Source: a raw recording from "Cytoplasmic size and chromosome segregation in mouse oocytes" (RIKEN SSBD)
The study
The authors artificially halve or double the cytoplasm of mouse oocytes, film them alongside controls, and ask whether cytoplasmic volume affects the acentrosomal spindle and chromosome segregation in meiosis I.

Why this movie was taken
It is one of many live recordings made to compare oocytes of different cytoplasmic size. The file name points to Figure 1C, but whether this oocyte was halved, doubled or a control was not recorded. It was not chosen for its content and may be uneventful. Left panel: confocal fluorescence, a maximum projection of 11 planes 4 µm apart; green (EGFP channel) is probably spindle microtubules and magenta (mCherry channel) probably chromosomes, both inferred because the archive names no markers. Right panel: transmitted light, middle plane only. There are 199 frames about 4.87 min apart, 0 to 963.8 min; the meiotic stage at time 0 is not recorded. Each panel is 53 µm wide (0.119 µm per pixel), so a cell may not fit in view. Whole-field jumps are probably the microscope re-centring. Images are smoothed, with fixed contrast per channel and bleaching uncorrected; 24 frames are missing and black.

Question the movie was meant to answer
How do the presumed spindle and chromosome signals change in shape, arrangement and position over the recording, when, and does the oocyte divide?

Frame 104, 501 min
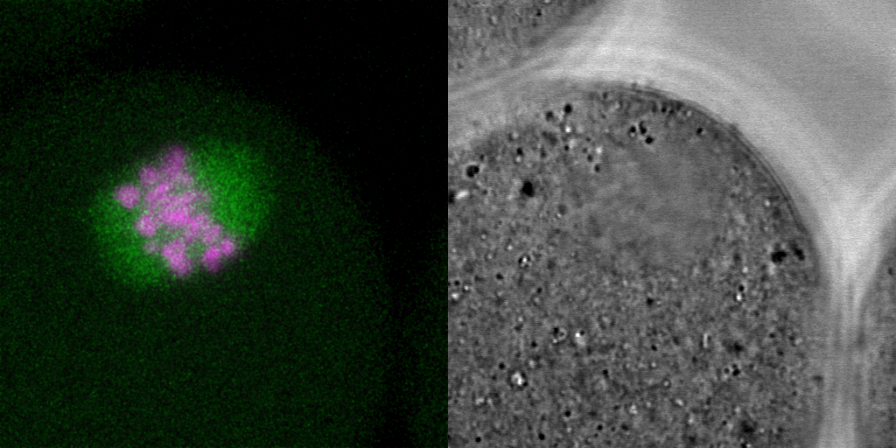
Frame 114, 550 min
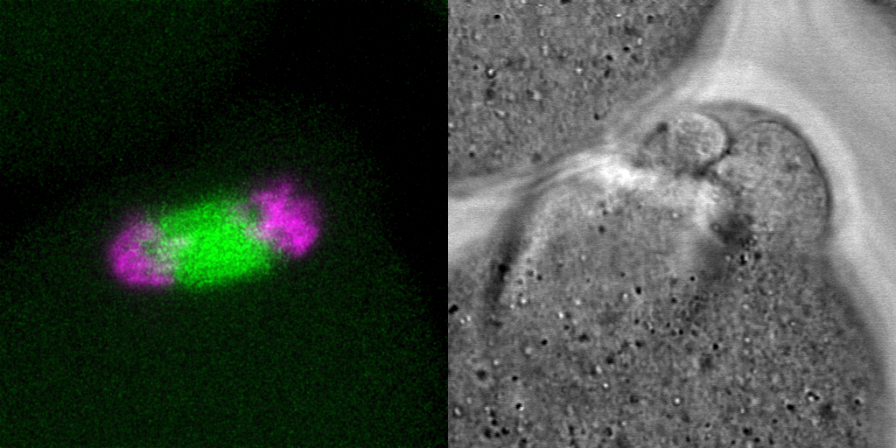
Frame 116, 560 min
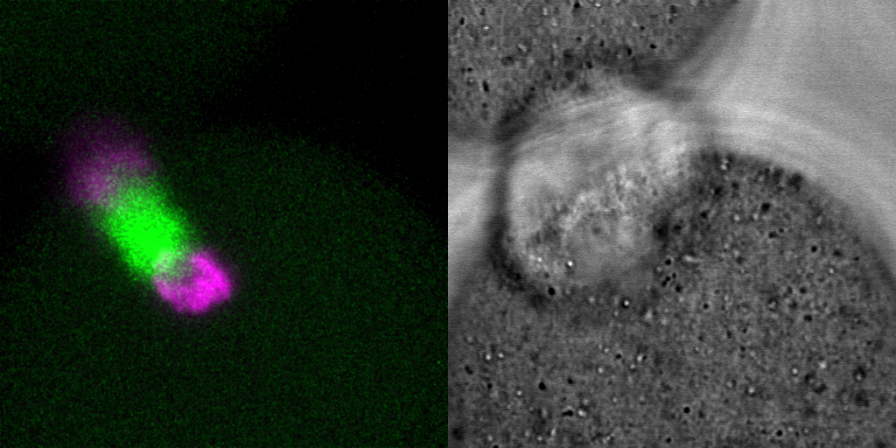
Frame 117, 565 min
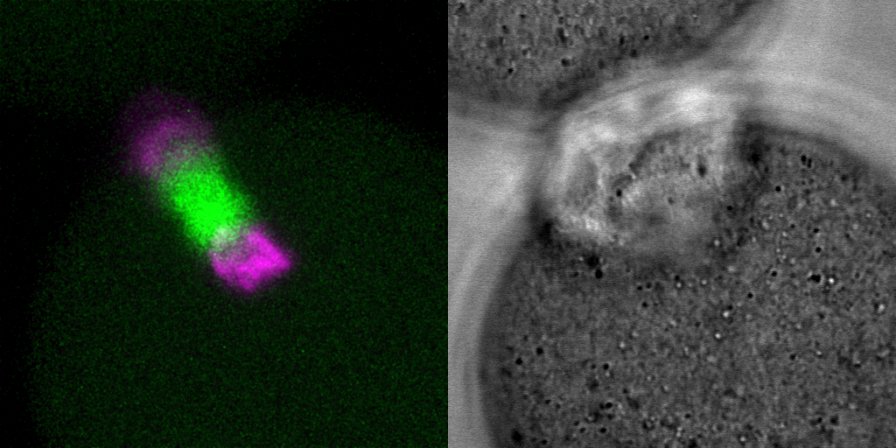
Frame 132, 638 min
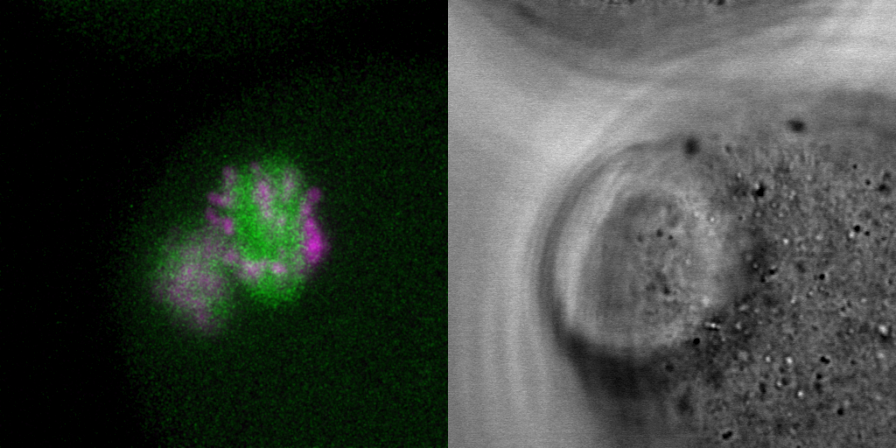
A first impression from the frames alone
Two cortical protrusions may compete before one becomes the polar body. Seen: at 550 min the anaphase spindle lies nearly parallel to the nearby surface. Transmitted light shows a rounded lobe with a small bleb near one chromosome set, and a second pale, granule-poor dome near the other. By 560 min only one pale bulge about 20 µm across is clear, and the axis has swung by at least about 65°. The smallest rotation would make the winning set the one opposite the set first called outer. Known: in meiosis II, chromatin near the cortex on both sides of a parallel spindle can raise two bulges, and one regresses as the spindle rotates. Inference: a similar choice may occur here in meiosis I, possibly favoured by a spindle that is large relative to a small cell. The notes describe a bleb and a lobe but not a bulge over each set. Rolling or a focus change could mimic the switch.

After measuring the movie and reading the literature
Two egg bulges, one polar body
In 1 of 3 dividing mouse egg cells examined, bulges appeared beside both separating chromosome sets and about ten minutes later only one bulge was visible, which became the polar body, but the images cannot show whether the other bulge really collapsed or simply moved out of view.

The decisive tests could not be run: the z-stack is not available, frame 115 is missing, and cell rolling could not be subtracted because granules decorrelate between frames. What follows is one event in one oocyte, out of three that divide among four movies viewed.

A mouse oocyte normally discards half its chromosomes by pushing one end of the anaphase spindle into a single bulge. In meiosis II the spindle starts parallel to the surface, both chromosome sets raise a bulge, and one collapses as the spindle turns (PMC8448345). Does this also happen here in meiosis I?

The shapes are real. Anaphase begins between frames 110 and 111. In frames 112 to 114 a rounded lobe with a bleb sits by the right set and a pale dome develops by the left set. The dome's rim lies inside the oocyte's own fluorescent outline, so it is not a neighbour or the cell edge. In frame 116 one bulge remains and becomes the polar body. The chromosome axis changes from 14 to -51 degrees in 9.7 minutes. The sets lie 8.5 and 9.1 um from the projected edge at frame 114, and 4.2 and 17.1 um at frame 116.

Which set won is inferred. Brightness continuity, rotation sense and the similar rim favour the left set. But in L16 equally bright sets became very unequal within three frames, so brightness is weak evidence. The left set was also the farther from the edge in frames 111 to 113, which fits a single leading set on the right.

The sampling could have produced the apparent switch. Transmitted light is one plane, so a lobe that turned away would vanish; the fluorescence is a maximum projection, so edge distances ignore depth. Later in this movie the axis swings about 86 degrees in five frames as the polar body moves round the oocyte. In-plane rolling alone should have left a lobe by the inner set, and none is there.

The other movies do not confirm it: 0 of 3. L16 blebs and its axis swings, without two clear domes. L27's two adjoining domes are one outpocketing that carries both sets out of the oocyte, which favours the single-protrusion rival. L18 showed no anaphase in sampled frames.

Oblique anaphase I spindles near the cortex, with early furrowing, are already reported (PMC6168559). I found no two-bulge contest in meiosis I, but the source paper's text was unavailable. Competition, Ran signalling and cell size are untested. This is a plausible single candidate for a known mechanism. A one-minute z-stack with membrane and actin labels would decide.

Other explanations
1. One large multi-lobed protrusion with blebs, cut by the single plane, that rounds up as the spindle turns (about 35%). FOR: lobe, bleb and dome adjoin; L16 blebs irregularly at the same stage; L27's two domes form one outpocketing. AGAINST: lobe and dome sit by opposite sets with a cleft between them.
2. Rolling of the oocyte or a focus change hides the right lobe or makes the swing (about 20%). FOR: the axis later swings about 86 deg in frames 129-134 while the polar body moves round the oocyte, so fast apparent rolling occurs here; the final bulge is out of focus. AGAINST: rigid in-plane rolling should keep the lobe near the inner set, but that set goes to 17.1 um from the outline with no lobe there. Out-of-plane rolling is not excluded.
3. Rotation the other way, about 115 deg, so that the right lobe wins. FOR: later apparent rolling is anticlockwise; brightness can change abruptly, as in L16. AGAINST: the right set would have to dim from 2241 to 1012 while the left brightens from 1646 to 2222. If both domes are real this is a variant of the lead reading, included in its 40%.
4. The pale dome is a neighbour or the cell edge (under 5%): its rim lies inside the oocyte's own outline.

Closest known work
Nearest, PMC8448345, opened: same - two protrusions over two DNA clusters, furrow between them, spindle rotation, one protrusion collapses, winner not predetermined; differs - mouse meiosis II, and the passages read do not report it in meiosis I.
PMC6168559, opened: meiosis I. Protrusion starts only after anaphase onset and envelops the leading pole; states that two protrusions form in meiosis II. Reports non-perpendicular anaphase I spindles (midzone to cortex 7.1 um against 23.8 um) that furrow about 10 min earlier. Cites Elbaz 2010 among findings suggesting a parallel meiosis I spindle that rotates 90 deg. Same - oblique anaphase I near the cortex; differs - no two-bulge contest in the passages read; Fig. 8d and 8f could not be seen.
PMC3179692, opened: meiosis II cap protrusion and a one-sided furrow help rotate the spindle.
PMC3690527, opened: a Cdc42-GTP cap over segregating homologues in anaphase I; two cortical protrusions in anaphase II.
PMC7341875, opened: protrusion and bulge routes in meiosis I; no two-bulge case in the passages read.
Elbaz 2010 was not opened.
Left as possibly new: only a single candidate of the two-bulge sequence in meiosis I.

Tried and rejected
Granule patch matching with rigid fits to subtract rolling: uninformative, too few inliers and correlation near 0.08 across anaphase. No synthetic-rotation control was run, so this says nothing for or against rolling. Neighbour-cell tracking: too few patches. Neighbour or cell-edge reading of the pale dome: rejected from the haze outline. Brightness as proof of set identity: demoted to weak support, because sets that were equal in L16 became very unequal within three frames. L27 as a clean replicate: rejected, since both sets left the oocyte; that whole-spindle exit lies outside this finding and was not pursued.

